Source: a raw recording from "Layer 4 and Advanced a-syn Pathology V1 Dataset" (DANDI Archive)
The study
Alpha-synuclein preformed fibrils, which seed Lewy-like aggregates, were injected into mouse primary visual cortex (V1), and neuronal calcium was later imaged in vivo: layer 4 at 3-6 months, and an advanced stage of pathology in Thy1-jRGECO1a mice from about 11 months.

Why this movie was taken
It is one of many runs collected to follow V1 activity. This live mouse was imaged 11 months after injection; the file does not say whether it received fibrils or was a control. The run is labelled DG, read as drifting gratings; stimulus times are not stored. Two-photon imaging of jRGECO1a, a red calcium indicator in excitatory neurons that brightens when they fire; it does not label aggregates. Left: fluorescence. Right: the same field as dF/F against each pixel's 30th percentile, black 0% to white +93%; fine speckle is noise, embossed edges are tissue motion. The clip covers 59.6 s (raw frames 268-867 of 1500, at 10 Hz); 4 raw frames are averaged, so 0.4 s per frame, which blurs fast events. Frames were rigidly aligned (shifts up to 5 px) and smoothed in time and space. Scale and imaging depth are not given; the view may be rotated or mirrored.

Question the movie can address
Which structures in this field change in brightness during the run, when, and how much of the change is tissue motion or noise?

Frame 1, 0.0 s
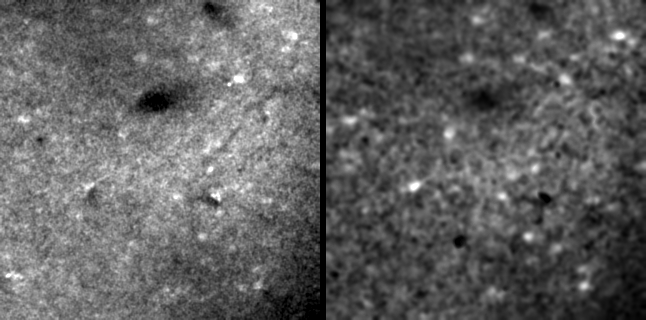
This is the visual cortex of a living mouse, where excitatory neurons carry jRGECO1a. When such a neuron fires, calcium enters through voltage-gated channels, binds the indicator and brightens it within tens of milliseconds. In Thy1-jRGECO1a lines the signal then falls by half in roughly 0.1-0.2 s (PMC6181368), so a structure that stays bright for a second or more has probably fired repeatedly. Drifting gratings normally drive V1 neurons selectively by orientation and direction, while the neuropil, the dense mesh of dendrites and axons, reports pooled activity. The run asks which structures are still active at this advanced stage, although the mouse's fibril status is unknown and aggregates are unlabelled.

The tissue is dominated by diffuse neuropil with scattered compact bright spots and few clearly outlined cell bodies. The large dark oval is probably a blood vessel, which contains no indicator and stays near zero in dF/F. Several spots, and a short process on the left, already sit above their own baseline, consistent with calcium in small somata or dendrites. Some spots bright in raw fluorescence may instead be indicator held in lysosomes, as described in these mouse lines (PMC6181368), or age-related lipofuscin, neither of which would follow firing. The neuropil is modestly raised, but one frame cannot separate activity from noise or a focus shift. The sharp dark patch beside a bright structure right of centre is most likely tissue displacement.

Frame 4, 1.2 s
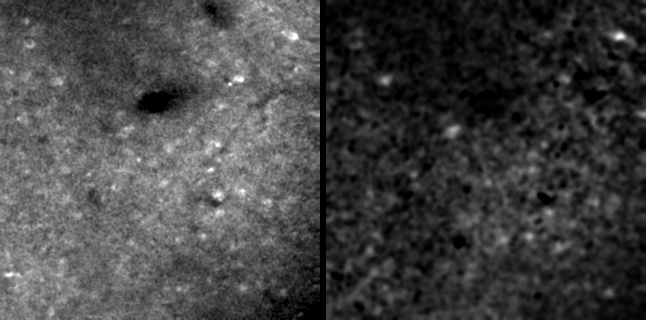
Pooled neuropil activity subsides over this second: the neuropil rise falls by about half, from roughly 32% to 16% between 0.4 and 1.2 s, first in the upper part and last in the lower centre. Falling synaptic and axonal calcium is the likeliest cause. The tissue did shift in depth between 0.0 and 0.4 s, when the bright structure right of centre and a fixed punctum right of the vessel dimmed, but from 0.4 s the bright structure keeps the same brightness, so the plane is nearly steady while the neuropil falls. The left-hand process fades in the same interval and its bright end breaks into two weak spots, which fits calcium being cleared. Small ring-shaped profiles, probably somata with indicator-free nuclei, become clearer at the upper left.

Local signals do not simply follow the neuropil. A compact spot right of the vessel and two in the lower right brighten at 0.4 s, stay up at 0.8 s and are largely gone by 1.2 s, a time course that fits brief calcium transients. A spot below and left of the vessel and another at the upper right stay raised, and one emerges at the upper left, so activity differs between structures. The fixed dark patch right of centre still looks like displacement.

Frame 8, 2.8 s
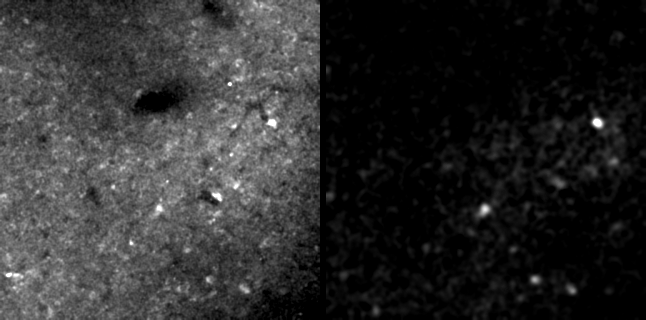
The last of the early pooled activity fades, and then the cortex moves back in depth toward a plane where its fine structure is sharper. From 1.2 to 1.6 s the neuropil eases to about 13% while the fixed structures do not change, so this part is probably falling calcium. From 2.0 s the bright structure right of centre and the small puncta sharpen, the soma-like rings at the upper left and the bright spot at the upper right fade, and one small punctum in the lower centre returns where dF/F had been a dark hole. The remaining fall to baseline by 2.8 s therefore mixes refocusing with calcium clearance, and depth can account for no more than about these last 13 points.

Against the now quiet neuropil, a compact structure at the right and another below centre brighten at 2.4 s and further at 2.8 s, with two weaker ones near the bottom. They exceed their own baselines while their surroundings fall, which makes them better candidates for calcium entry in small somata or dendrites. Residual focus mismatch could still contribute; decay in a stable plane would strengthen the case.

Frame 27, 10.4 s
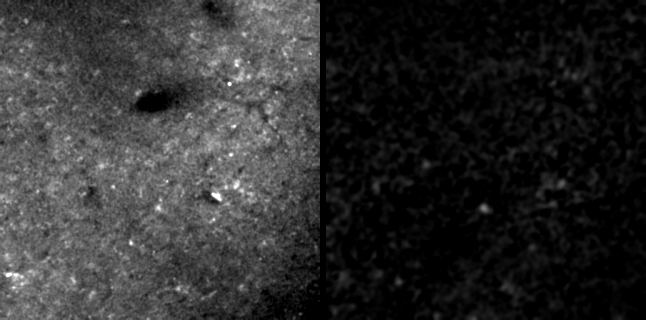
Several neurons now show the stable-plane decay that was missing before, so their signals are most likely calcium. The vessel and the constant puncta hold their shape and position while individual compact structures rise and fall on separate schedules, which a shared focus shift would not easily produce.

The right-hand structure is still high at 4.0 s, when a neighbour toward the vessel peaks; by 5.2 s the first has largely faded and the neighbour has dropped to about half. A structure below the vessel peaks around then and is gone by 8.0 s, while a weaker one right of centre is clearest at about 6.0-6.4 s. The structure below centre stays bright through 8.0 s, then drops sharply by 9.2 s. That outlasts a single indicator transient, so it probably reflects repeated firing, perhaps to a preferred grating, though stimulus times are unknown.

The neuropil rises only slightly around 4.0 s. By 9.2-10.4 s the field is near baseline, with just a faint residual or renewed signal below centre. The small, round profiles could be somata or dendrites in cross-section.

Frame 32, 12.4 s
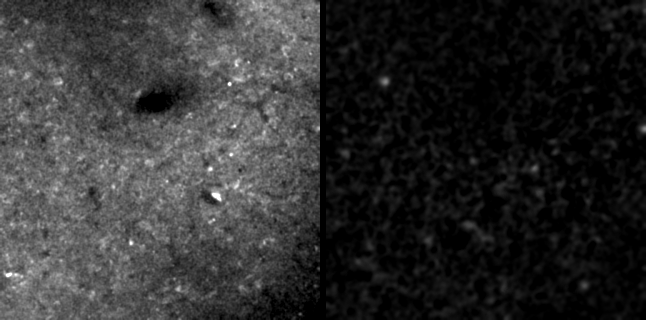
The cortex stays mostly quiet while activity passes from one small structure to a few others. The structure below centre dims through 10.8 s and is lost in the background by 11.2 s, as expected if calcium is being cleared after its last firing. This decay does not settle whether its faint signal was residual or renewed.

A compact structure at the upper left is barely detectable at 12.0 s and clear by 12.4 s, and it also brightens in raw fluorescence. Its neighbours and the vessel hold steady, so calcium entry into a small soma or dendrite is the likeliest cause. Another rises at the right margin from 12.0 s, but it is cut by the field border, where small shifts could mimic activity. Weaker signals right of centre, below centre and at the lower right are less certain.

The left-hand neuropil rises slightly from 11.2 to 12.0 s, then subsides. This could be weak pooled activity or a small focus change.

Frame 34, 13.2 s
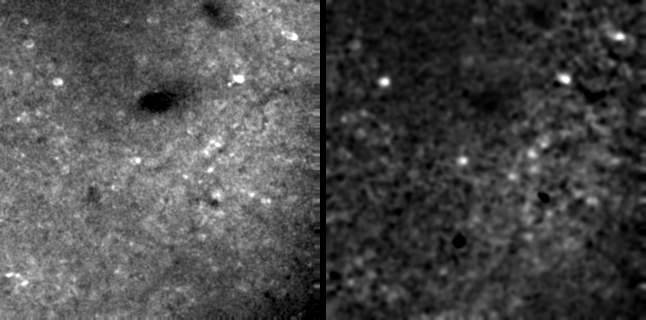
The cortex is probably shifting in depth again, so much of this broad rise should not be read as firing. The constant punctum in the lower centre weakens by 12.8 s and is almost gone at 13.2 s, leaving the same dark hole in dF/F as near the start. The bright structure right of centre also dims sharply, while a soma-like profile appears at the upper right. The vessel barely moves sideways, which favours axial displacement, and new tissue entering the plane would raise dF/F without any calcium change. Movement or arousal could also truly activate neuropil, but the two cannot be separated here.

The upper-left structure remains the best calcium candidate: it began rising while the plane was stable and brightens further at 12.8 s, though later gain may be partly focus. The structure right of the vessel and the cluster right of centre reach no more than they did in the similar displaced view near the start, so new firing there is unproven. The structure below the vessel reaches about 90%, against roughly 50% in that earlier view, so some calcium entry there is likely.

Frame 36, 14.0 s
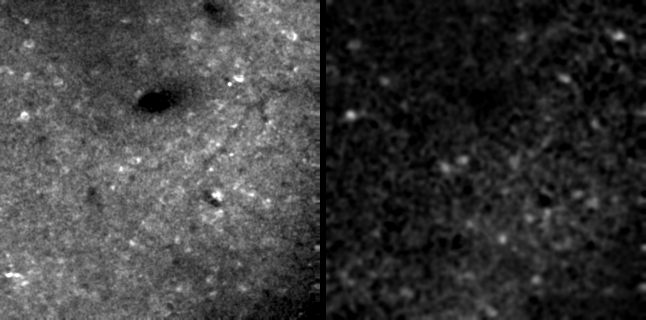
The cortex is moving back toward its usual plane, so most of the broad dimming is probably optical rather than neurons falling silent. The displaced view holds through 13.6 s. By 14.0 s the neuropil drops in one step, the dark hole in the lower centre fills in as its punctum faintly reappears, and the bright structure right of centre recovers. The structure right of the vessel and the cluster right of centre dim mainly with this return, which weakens the case that they had fired.

The upper-left structure behaves differently: it is already clearly dimmer at 13.6 s, while the hole and the structure right of the vessel barely change. That is better explained by calcium clearance, and it strengthens its earlier reading as active.

A soma-like profile near the left edge becomes bright at 14.0 s as its surroundings fall, and a weaker spot appears below the vessel. Both could be new calcium entry, but the plane is still settling, so this is provisional.

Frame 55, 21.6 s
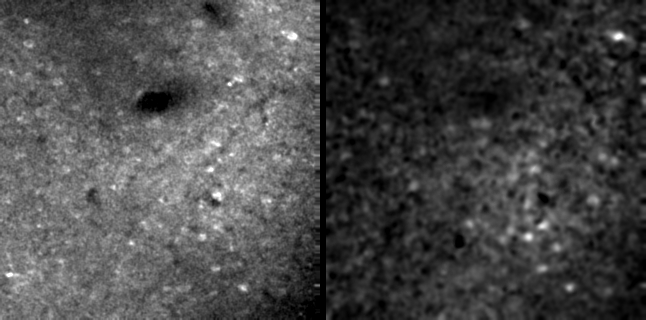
The cortex stays near one focal plane from 15.2 to 20.4 s, so individual neurons can be followed again. The lower-centre punctum, whose loss left the dark hole, is not constant as I had called it: it brightens well above baseline at 15.2 s, is back near baseline at 16.4-16.8 s, climbs through 17.6 s to its brightest at 18.0-18.8 s, then stays high with a small second rise at 20.0 s. The vessel and the bright structure right of centre hold steady meanwhile, so repeated calcium entry into a small soma or dendrite is likely.

Others are active more briefly. A structure just below the bright one is raised at 15.2 s, several scattered structures at 16.4 s, and one at the upper left at 19.6-20.4 s, peaking at 20.0 s, while the neuropil stays low.

From 20.8 s the tissue has probably shifted in depth again, and by 21.6 s the hole is back, the upper-right soma-like profile has reappeared and the neuropil is brighter, most strongly right of centre. The new spots there are therefore not secure evidence of firing, and the punctum's disappearance is not calcium decay.

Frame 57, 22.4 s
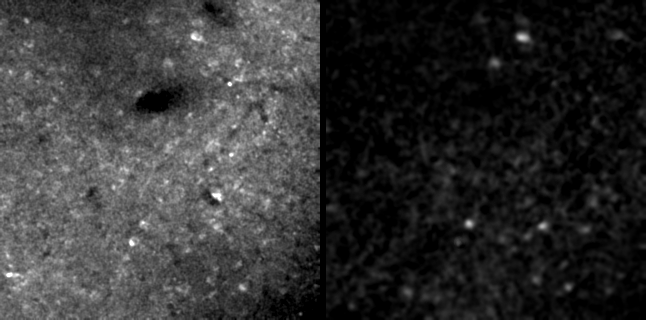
The cortex is probably settling back toward its usual plane, while a few neurons stay above baseline. The neuropil falls in two steps, the upper-right soma-like profile fades, and the lower-centre punctum returns in place of the dark hole and is already above its own baseline by 22.4 s. As at 14.0 s, this broad dimming is better explained by refocusing than by neurons falling silent together, although falling neuropil calcium could add to it.

Two compact structures go against that fall: one beside the punctum, which brightens at 22.0 s, and one below the bright structure right of centre, which is already bright at 21.6 s and peaks at 22.0 s. Both remain high, though somewhat dimmer, at 22.4 s, which fits calcium entry followed by the start of clearance. A third, above the vessel, is weak at 22.0 s and bright at 22.4 s, and a soma-like profile between it and the vessel rises more modestly. Their late rise near the baseline plane makes firing likely, but stable frames are needed to exclude residual focus change. Other spots that were bright at 21.6 s fade with the neuropil, so they were probably mostly displaced tissue.

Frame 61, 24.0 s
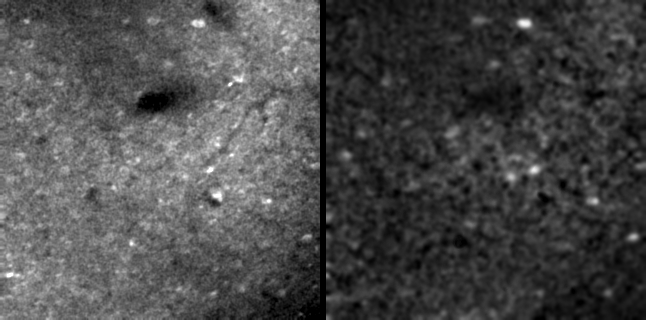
Calcium is probably being cleared from several recently active neurons before pooled activity rises and the cortex shifts in depth again. The structures beside the lower-centre punctum and below the bright one dim sharply by 22.8 s, while the punctum and bright structure hold steady. That selective fall strengthens the earlier reading of firing in both.

The structure above the vessel stays high at 22.8 s and is nearly gone at 23.2 s, but a soma-like profile next to it is already coming into view by 23.6 s, so focus may have hastened its loss. The soma-like profile nearer the vessel fades more gradually.

At 23.6 s the neuropil has risen by about 7 points while the bright structure and the other fixed puncta are still unchanged, so this onset is probably real pooled calcium. By 24.0 s, with the neuropil about 19% up, the punctum is weak and the bright structure dims and changes shape, so displacement now adds to the rise. One spot right of centre is faint at 23.2 s and climbs through 24.0 s, when a neighbour joins it; this cluster also brightened in earlier shifts, so calcium entry there remains unproven.

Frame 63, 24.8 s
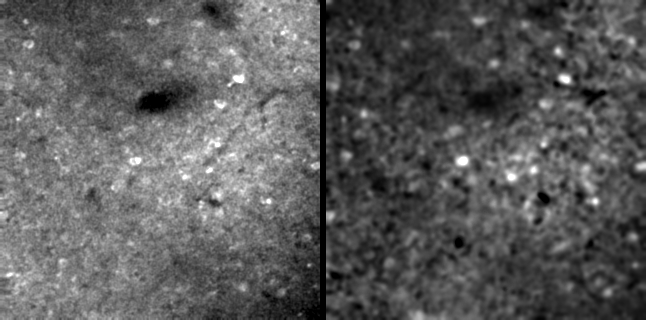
The cortex is probably being displaced further in depth while pooled activity is also raised, so the imaging plane now cuts through a different set of cells. By 24.8 s the lower-centre punctum and the bright structure right of centre are almost gone from dF/F, leaving deeper dark holes, while the vessel barely moves sideways. Soma-like rings become clearer at the upper left and right of the vessel. The neuropil reaches about 29% above baseline, against about 20% in the two previous displacements, and its rise began before the plane moved, so real neuropil activity probably adds to the focus change. The soma-like profile near the top, strong at 24.0 s, is much weaker by 24.8 s, as expected if it passed through focus, although calcium clearance could contribute.

The cell below the vessel is weak at 24.0 s, bright at 24.4 s and a brighter ring by 24.8 s, probably cytoplasmic indicator around a nucleus. In the similar displacement at 21.2 s it stayed weak, so entry into the plane alone does not explain this and firing is likely. In the right-of-centre cluster, both main spots are near the display ceiling at 24.4 and 24.8 s, which fits either calcium entry or passage through focus.

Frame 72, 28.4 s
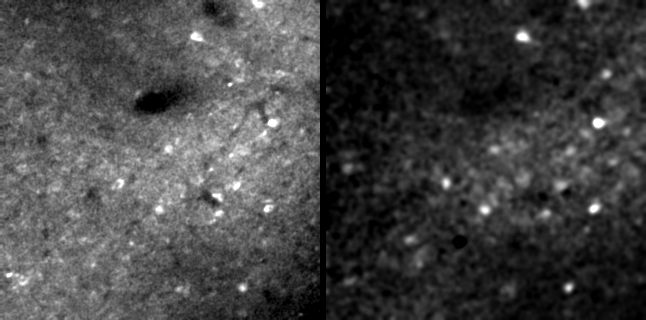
The cortex enters a spell of broad activity: many neurons and the surrounding neuropil stay bright after the tissue has come back close to its usual plane. From 25.6 s the bright structure right of centre and the fixed puncta regain their usual brightness, and by 27.6 s most of the fine structure is restored. Yet the neuropil is still about 29% up at 26.0 s and 14% up at 28.4 s, several times its usual fluctuation. Displacement cannot explain that, so pooled synaptic and dendritic calcium is really raised and slowly declining, perhaps with arousal or a grating. The cell below the vessel falls back toward the neuropil.

Individual cells fire on separate schedules within this state. One near the right margin climbs from 25.6 s and stays at the display ceiling through 28.4 s, while its neighbour toward the vessel is bright only at 26.0-26.4 s. One below the punctum is active at 25.6-26.8 s, and one just below the bright structure through 28.0 s. A structure above and right of the vessel is bright at 26.0-26.4 s, dips, and is brighter again at 28.4 s, like two bouts of firing. The lower-centre punctum remains visible as a faint spot; its dark hole in dF/F from 27.6 s mainly means that this cell is silent.

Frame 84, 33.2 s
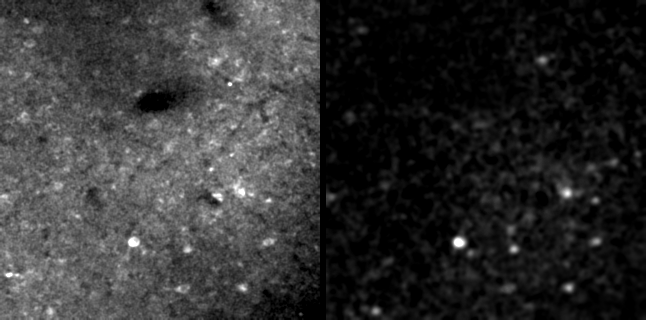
The broad active state continues near the usual plane, changes its members, and ends with a short displacement. From 28.8 to 31.2 s the fixed structures keep their brightness, the silent lower-centre punctum remains faintly visible, and the neuropil stays about 15-21% up, so pooled calcium is still raised. The structures near the right margin, below centre and above the vessel fall together between 29.2 and 30.0 s, which in a steady plane fits calcium clearance after shared firing. Others rise as they fall: one near the lower left edge is bright at 29.2-30.4 s and one right of the bright structure from 30.0 s. A change of grating could do this, but stimulus times are unknown.

The punctum begins to climb at 31.2-31.6 s and keeps rising through 32.0-32.4 s, when the bright structure dims and the mottled dF/F shows a real displacement. Moving out of focus should have dimmed it, so renewed calcium entry is likely. Structures on either side of it are bright at 31.6 s; the left one is lost by 33.2 s, while the right one stays clearly raised. The structure above the bright one is high from 30.8 to 32.4 s, probably firing, and mostly gone by 33.2 s. By then the plane is restored and the neuropil is only about 4% up, far below its level in nearly the same plane at 31 s, so pooled activity has really fallen.

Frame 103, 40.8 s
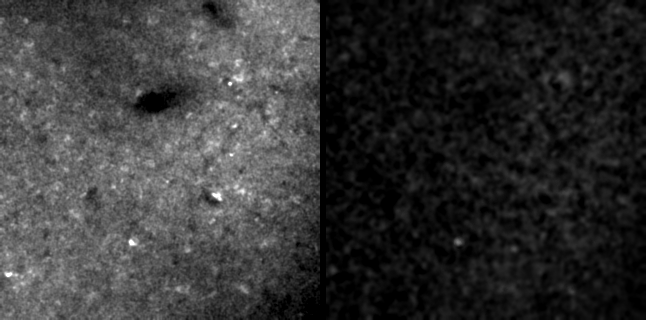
The cortex stays near its usual plane, and calcium is probably being cleared from small neuronal structures as their firing wanes. The lower-centre punctum remains high through 35.6 s, drops to less than half by 36.8 s, recovers to about 60% at 38.4-38.8 s and eases to about 36% by 40.8 s. Because the vessel and the bright structure right of centre largely hold, this decay supports repeated firing that slows, although the punctum's changing outline allows a small focus contribution.

Other structures follow different schedules. One in the left-hand tissue is bright at 34.0-34.4 s and gone by 35.6 s, fitting a brief transient. The structure just below the bright one is active at 34.4-35.6 s, then lost. The one to the right of the punctum fades slowly from 33.2 to 36.4 s. The one to the bright structure's right weakens after 33.6 s, rises again by 38.4 s and fades, probably a second calcium entry.

The neuropil is at its lowest from 34 to 40 s. By 40.8 s it is slightly and diffusely raised while most compact signals have vanished. Weak pooled activity or the start of another focus shift would both fit.

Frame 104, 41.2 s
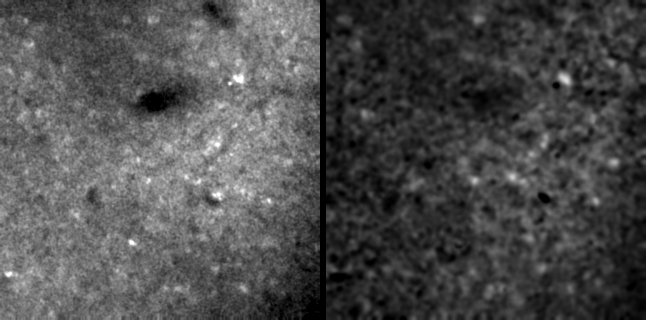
The cortex has probably shifted in depth again, carrying different cells and neuropil into the imaging plane, so this abrupt broad rise is weak evidence for firing. Within 0.4 s the soma-like profile right of the vessel becomes bright, the bright structure right of centre dims and leaves a dark hole in dF/F, and several small puncta in the upper right vanish, while the vessel barely moves sideways. That profile was already faintly raised at 40.8 s, which favours the start of a focus shift over pooled activity for the diffuse rise then. The soma-like profile in the far upper right, prominent at 13.2 and 21.6 s, is only weakly raised this time.

The lower-centre punctum shrinks and returns roughly to its baseline without leaving a full hole. It was active just before, so its fall mixes loss of focus with calcium clearance and cannot be read as clearance alone. The right-of-centre cluster, a few compact spots toward the field centre and one near the right margin brighten together. Motion-related arousal could genuinely activate some of these neurons, but their shared onset with the shift leaves calcium entry unproven.

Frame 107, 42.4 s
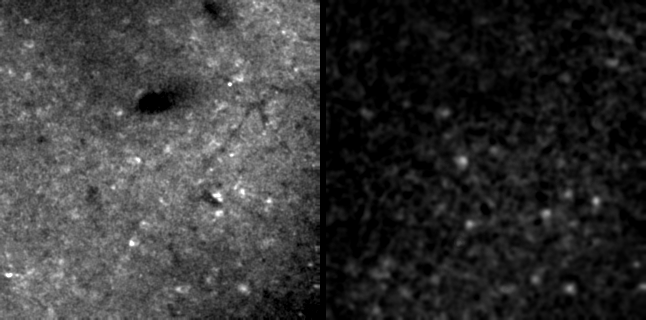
The cortex is probably returning to its usual plane, while a few small neuronal structures stay active. The displacement is deepest at 41.6 s, then the neuropil falls in two steps. By 42.4 s the soma-like profile right of the vessel is nearly gone, the bright structure right of centre recovers and its hole shrinks, and the lower-centre punctum sits near baseline. The right-of-centre cluster fades with this return, so its brightening was probably mostly displaced tissue.

The structure below the vessel is different. It is weak at 41.2 s, bright at 41.6 s, strongest at 42.0 s when the plane is already returning, and only partly dimmer at 42.4 s. It also stayed much weaker in the comparable displacement at 21.2 s. Calcium entry followed by early clearance explains this better than refocusing. A structure to the right of the bright one stays raised through 42.4 s, and the one just below it is clear from 42.0 s; both are probably firing.

New signals beside the punctum and at the lower right emerge as the plane settles, so they remain provisional.

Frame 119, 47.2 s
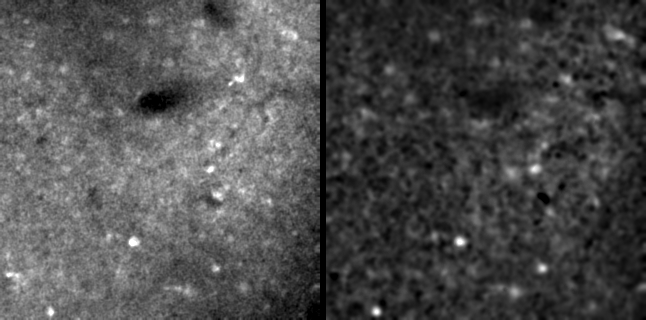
The lower-centre punctum is probably firing repeatedly while most of the surrounding cortex stays quiet. From near baseline at 42.4 s it rises at 43.2 s and is high at 44.0 s, dips at 44.8 s, then is high again at 45.6-46.4 s. The vessel and bright structure right of centre hold steady and the neuropil stays very low, so calcium entry, partial clearance and renewed entry fit better than focus.

A structure just above and left of the bright one is active at 43.2 s, weaker at 44.0 s and lost by 44.8 s, like a brief transient. The structure below the vessel is gone by 43.2 s, supporting calcium clearance there. Another beside the bright one rises at 46.4 s.

By 47.2 s the tissue has probably shifted in depth again: the neuropil brightens, the upper-right profile returns and the bright structure leaves a hole. New spots near the bottom and in the right-of-centre cluster are therefore insecure. The punctum stays bright, unlike at 13.2 s, although the bright structure is dimmed about as much as then. High calcium in the punctum explains this better than a smaller displacement.

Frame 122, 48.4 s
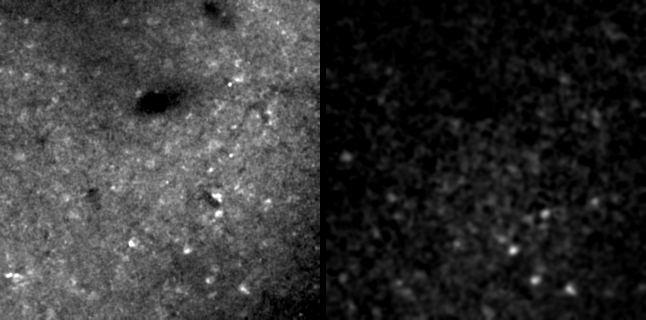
The cortex is probably returning to its usual plane, with a few small structures near the lower-centre punctum staying active as the rest goes quiet. The displacement is deepest at 47.6 s, when the neuropil is also brightest, and persists through 48.0 s. By 48.4 s the neuropil drops to near baseline, the upper-right profile nearly vanishes and the bright structure's hole fills in. The right-of-centre cluster and a spot toward the right margin fade with this return, so their firing remains unproven.

The punctum falls to about half its height at 47.6 s and to about a quarter at 48.0 s. Deeper displacement could explain the first step, but the second comes as the plane is returning, so calcium clearance is likely. A spot near the bottom left fades gradually through 48.0 s, before the plane has fully returned, which favours calcium clearance there.

The structure just below the bright one and another at the lower right are already raised at 48.0 s and hold or strengthen as the neuropil falls, so calcium entry is likely. Two others, right of and below the punctum, become clear only at 48.4 s and remain provisional.

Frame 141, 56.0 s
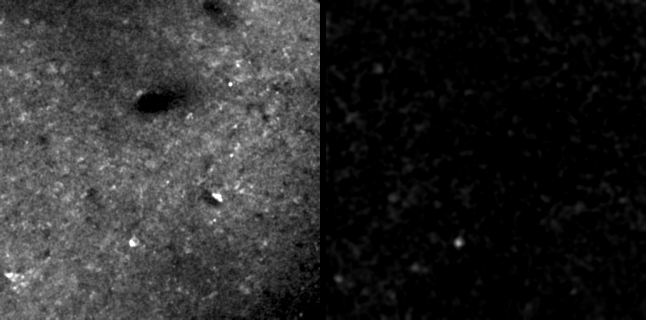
The cortex stays close to its usual plane, so this interval mainly shows calcium clearing from a small active group while the lower-centre punctum fires again, less strongly than before. The neuropil stays low, and the vessel and bright structure hold. The structure just below the bright one is lost by 49.6 s, when the one below the punctum is already weak. The structure right of the punctum stays high at 49.6 s and is gone by 50.8 s. These separate decays near baseline make calcium entry likely even in the two I had called provisional. The lower-right structure stays bright through 51.2 s, then fades slowly, suggesting longer or repeated firing.

The punctum is raised at 49.6 s to about half its level at 45.6 s, falls near baseline at 52.0 s, then climbs back to about the same half level by 54.4-56.0 s, probably renewed calcium entry. The neuropil rises only a few per cent around 51.2-51.6 s and the fixed structures do not change, so focus contributes little to the low point.

A structure above and right of the vessel appears at 54.4-54.8 s, also in raw fluorescence, and is gone by 56.0 s, which fits a brief calcium transient.

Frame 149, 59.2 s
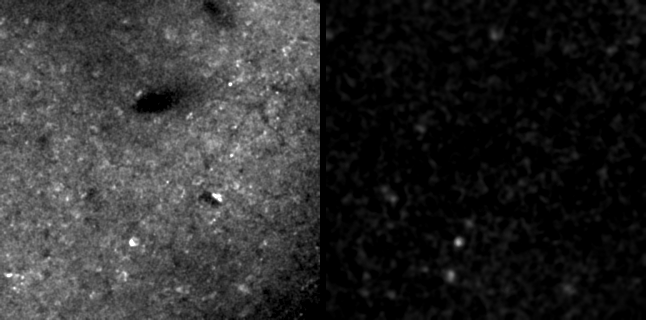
The lower-centre punctum probably goes through another cycle of calcium clearance and renewed entry, while its neighbours become active at different times. Its dF/F falls through 56.4 s to a low level at 57.2-58.0 s, then is back to roughly half its strongest level by 58.8-59.2 s. A structure below and left of it does the opposite, faint earlier, clear though modest at 57.6-58.0 s and almost gone by 58.8 s. Opposite changes in quiet neuropil, with the vessel and bright structure steady, favour separate firing over a shared focus shift.

By 59.2 s the neuropil is slightly raised across the field. The bright structure right of centre and the other fixed puncta keep their brightness, so weak pooled activity is more likely than another depth shift. A structure just below the punctum brightens at 59.2 s in this steady plane, which makes calcium entry likely. A soma-like profile near the top rises only slightly and is uncertain.

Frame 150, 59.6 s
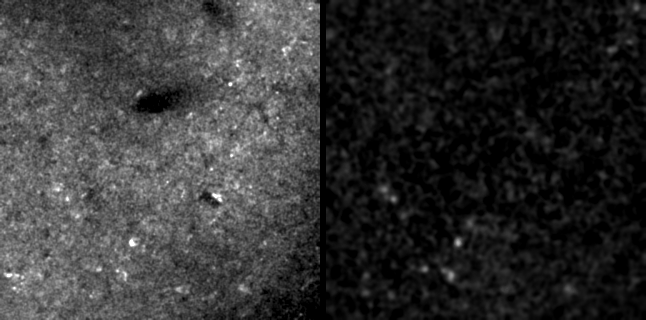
The cortex ends the clip with a small, diffuse rise in neuropil and a few small structures becoming active. The bright structure right of centre dims by only a few per cent, the other fixed puncta keep their brightness, and the cell right of the vessel that marked earlier displacements does not appear. Weak pooled activity is therefore more likely than a depth shift. The final frame is noisier than the others, so apparent sharpening of puncta and small changes in outline mean little.

The soma-like profile near the top is lost within 0.4 s, but it was barely above the noise, so neither firing nor focus can be inferred. Two adjacent spots in the left-hand tissue, already faint at 59.2 s, brighten in raw fluorescence too. They could be active parts of one neuron or two small cells, and with the plane steady calcium entry is the better reading. A spot left of the structure below the punctum returns where one was active at 57.6-58.0 s, probably a second bout.

The punctum stays clearly raised, and the structure below it remains bright. Both probably still hold raised calcium, although the clip ends before decay could test this.

